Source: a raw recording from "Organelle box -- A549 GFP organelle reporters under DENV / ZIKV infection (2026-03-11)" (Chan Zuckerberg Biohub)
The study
Live A549 human lung adenocarcinoma cells, each well carrying one GFP-tagged organelle marker, were imaged in 3D every 6 h on a spinning-disk confocal in two uninfected wells, a Dengue-virus well and a Zika-virus well. The collection allows organelles and cell shape to be compared across these conditions.

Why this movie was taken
It is one of 9 Zika-well fields with this marker, not chosen for what it shows. Left: GFP-tagged PNPLA2, a marker for lipid droplets, as the archive's maximum projection (may not span the full cell depth), gamma 0.7, fixed contrast; the brightest parts can saturate. Right: label-free phase of the same field, one plane, reconstructed from brightfield. 0.353 µm per pixel. Four frames, at 0, 6, 12 and 18 h after the first; filming began a few hours after virus was added, exact delay and dose not given. No channel reports which cells are infected. Cells can move, divide or detach unseen between frames. Bleaching, drift and focus are uncorrected. Fields of one well may overlap and are not independent replicates.

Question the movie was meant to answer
In a well given Zika virus, do the PNPLA2-GFP signal and the cells' number, shape and phase texture change over 18 h, or stay as they were, and does any change differ from that in uninfected wells?

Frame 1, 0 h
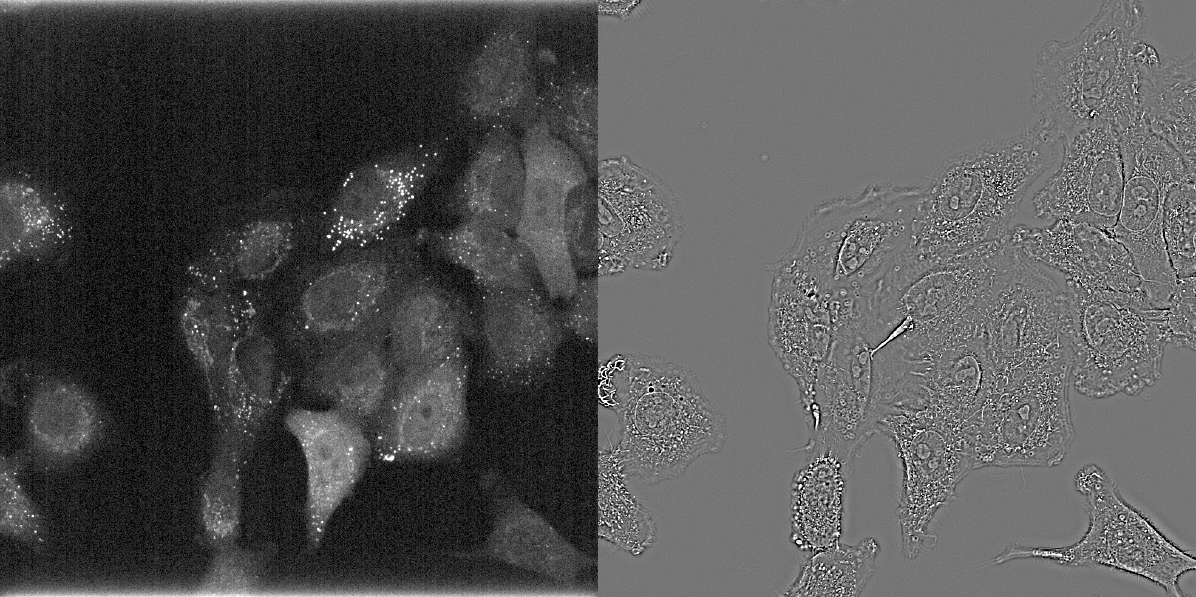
These A549 cells store surplus fatty acids as triglyceride in lipid droplets, and PNPLA2 (ATGL), the lipase tagged here, makes the first cut that releases them for mitochondria and membrane synthesis. The enzyme moves between a dispersed pool and droplet surfaces, so puncta report lipase-coated droplets and haze reports unbound protein; neither measures lipolysis, which also depends on the co-activator CGI-58 and the inhibitor G0S2. Zika copies its RNA on remodelled ER, the membrane from which droplets bud. In other work, flaviviruses have consumed droplets or altered their number, depending on cell type and time, so the question is whether the droplet pool shifts here.

At this first time point, some hours after virus was added, the cells differ widely. One cell at the island's edge carries dozens of bright droplets around its nucleus, several neighbours have sparse, small puncta, and others hold mostly diffuse PNPLA2 that also fills the nucleus but spares nucleoli. Such variation probably reflects uneven expression and lipid stores. Most cells are flat and spread, with clear nuclei and nucleoli in phase; one compact, granular cell below the island could be stressed or simply less spread. No widespread cytopathic effect is evident, and infection cannot be assigned to any cell.

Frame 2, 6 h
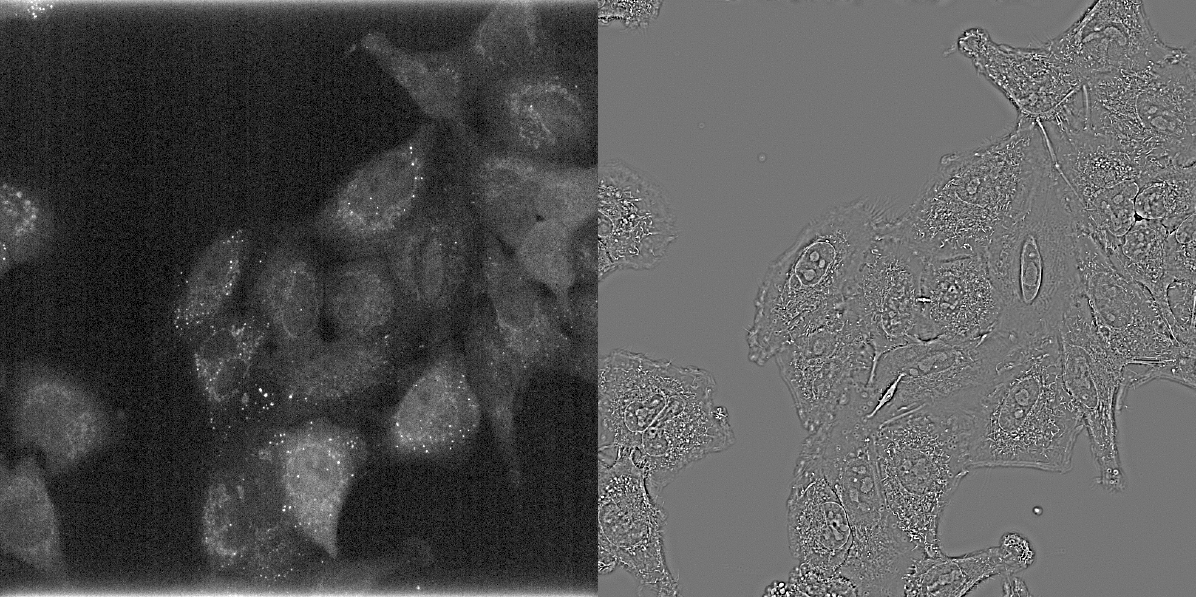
The cells lose much of their droplet-bound PNPLA2 across the field while they keep crawling. Bright puncta fall by about half, from roughly 400 to 200, and excluding the richest cell barely changes the proportion. Where that cell sat at the island's edge, a similarly shaped cell now has about 18 puncta instead of 69, over diffuse enzyme, and a second droplet-rich cell, lying apart from the island, also has far fewer. The cells may have burned triglyceride by lipolysis or lipophagy, or PNPLA2 may have left the droplet surface. Diffuse signal dims only slightly, so bleaching alone explains it poorly; focus or an unseen exchange of cells could contribute.

The loss is uneven. The bright, tapering cell and its rounded-triangular neighbour keep their puncta, about 40 and 30, and cells along the island's free edge still carry clusters. Some cells show faint curved, perinuclear signal, as a few did at 0 h, possibly enzyme on ER.

The compact, granular cell below the island appears to have spread and joined its neighbours, favouring "less spread" over dying. Nuclei and nucleoli remain clear, so there is no general cytopathic effect, and the droplet loss cannot be attributed to Zika from this field.

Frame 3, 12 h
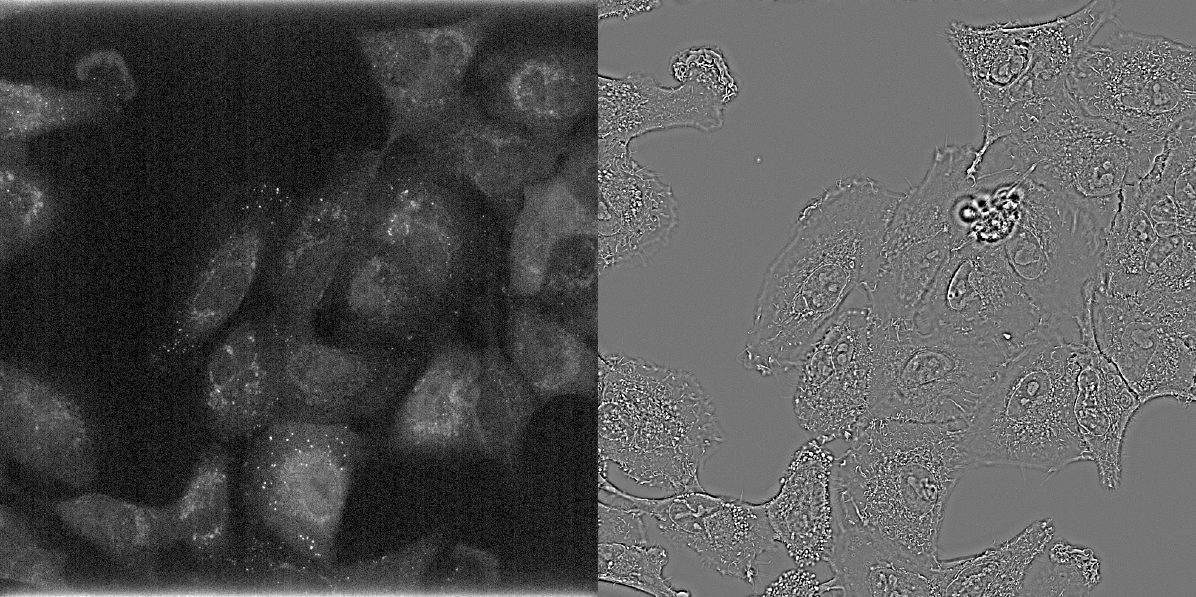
The cells' droplet-bound PNPLA2 falls only a little further, while curved perinuclear signal stands out more as puncta thin. Two cells along the free edge show crescents beside the nucleus with fewer separate puncta, and the rounded-triangular cell drops from about 30 bright puncta to 11, leaving juxtanuclear haze and strands. Similar arcs were present in a few cells at 0 h, so this may be a standing pool unmasked by droplet loss rather than enzyme moving there. It could be ER or pre-Golgi membrane, through which PNPLA2 reaches droplets in other work (PMC3138737), or clustered small droplets. Zika remodels perinuclear ER, but nothing here marks virus. The tapering cell, if the same one, has broadened and kept about 40 droplets.

A cluster of refractile, rounded fragments now lies on the island, probably an apoptotic cell or its debris; the death itself was not seen. It sits about 10 µm from where the formerly droplet-rich cell lay at 6 h, so that cell may be the one lost, though neighbours crawl as far. Bright PNPLA2 patches overlap it and may belong to the remains or the cell beneath.

By the lower gap, a compact, granular cell again stands where one did at 0 h, attached to a cell that bridges toward the separate group; if it is the same cell, it has spread and drawn in again. Most others remain spread with clear nuclei. One possible death does not establish viral cytopathic effect.

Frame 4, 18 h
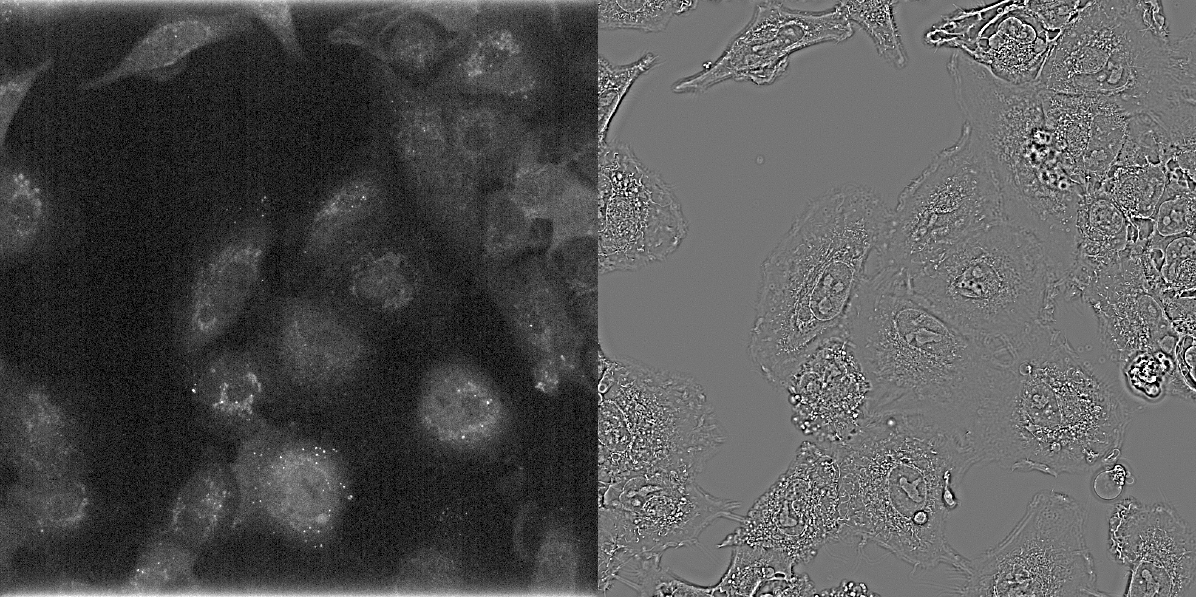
The cells thin their scattered droplets further, and in several the remaining PNPLA2 sits close to the nucleus. Bright puncta fall to about 140, a third of the number at 0 h. The free-edge cell that had puncta and small clumps at 12 h now has thick perinuclear patches and looks compact and granular in phase, with its nucleus hard to see. The rounded-triangular cell has drawn its bright region into a disc, with a perinuclear arc and a few droplets, and a largely diffuse cell shows a broken ring. The enzyme probably coats clustered droplets or secretory membrane; Zika-remodelled ER is possible, but so are cell rounding and ordinary lipid turnover. The formerly tapering cell keeps about 30 dispersed droplets and another stays diffuse, so the shift is not uniform.

Refractile granules now lie over a cell above the former debris site with only faint PNPLA2. If they are the same remains, possibly engulfed, the bright patches at 12 h more likely belonged to the cell beneath. Two rounded bodies lie at the island's right edge: a granular one overlapping bright PNPLA2 at the end of a narrow cell, and a pale, balloon-like one near where another narrow cell lay. They suggest additional deaths or detachment, though neither was seen. Most cells remain spread with visible nuclei. Without an infection marker, these changes cannot be assigned to Zika.

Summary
A549 cells store triglyceride in lipid droplets, and the lipase PNPLA2 moves between a dispersed pool and droplet surfaces, so its puncta mark coated droplets rather than lipolysis itself. At 0 h cells differed widely: one island-edge cell was packed with bright droplets, while others held sparse puncta, diffuse enzyme or faint perinuclear arcs. By 6 h bright puncta had halved across the field, not just in that cell, and by 18 h only a third remained; cells may have spent lipid or released the enzyme. At 12 h and 18 h crescents, patches and a broken ring beside the nucleus stood out more in several cells. This could be clustered small droplets or enzyme on ER or pre-Golgi membrane. The bright, formerly tapering cell kept dispersed droplets throughout. Meanwhile cells crawled, spread and drew in. Refractile remains lay on the island at 12 h, near where the droplet-rich cell had been, and rounded bodies appeared at its edge at 18 h, suggesting a few deaths, while most cells stayed attached with visible nuclei.

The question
Partly. In this field bright PNPLA2 puncta per cell-covered area fell about 70% over 18 h, mostly in the first 6 h. A second Zika-well field fell about 55%, and four uninfected fields from two wells fell about 15 to 45%, so the loss is steeper here but overlaps in kind. Mean cell signal fell about 30% here, against about 7% in the other Zika-well field and 5 to 20% in uninfected ones, so dimming or focus explains part, though puncta also fell relative to cell signal. Perinuclear arcs and rings are not specific: uninfected cells show them too, and some cells here had them at 0 h. Shapes changed mainly through crawling, spreading and drawing in. A few cells looked compact and granular and a few probably died, but rounded cells and debris also occur in uninfected fields. There was no obvious net cell loss, although cells crossed the field edges. Cell cover grew less after 12 h than in the uninfected fields, a weak hint since flat cells are hard to outline. Few wells, non-independent fields and no infection marker mean a Zika effect is not shown. In other work, A549 cells given a higher known dose (one infectious unit per cell) began rounding around 24 h (PMC9431523), so little cytopathic effect here is not evidence against infection.

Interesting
1. Bright PNPLA2 puncta dropped more in both Zika-well fields examined than in four uninfected fields. Zika lowered droplet number in Huh-7 liver cells at 24 h (PMC7381349), but raised it in neural cells (PMC9992922). Sure of the drop here, unsure of the link to virus. Neutral-lipid dye with viral-protein staining in replicate wells would test it.

2. Some cells carried PNPLA2 signal throughout the nucleus except the nucleoli, clearest at 0 h. This could be nuclear enzyme, or free GFP cleaved from the fusion; cytoplasm projected over the nucleus is less likely to spare nucleoli. Moderately sure of the pattern, unsure of the cause. Optical sections and a GFP immunoblot would test it.

3. Refractile remains on the island at 12 h were followed by refractile granules over a nearby cell at 18 h. A neighbour may have engulfed a dying cell, which could deliver lipid or virus to it. Low confidence, as six hours passed unseen. Imaging every few minutes with caspase and lysosome reporters would test uptake.

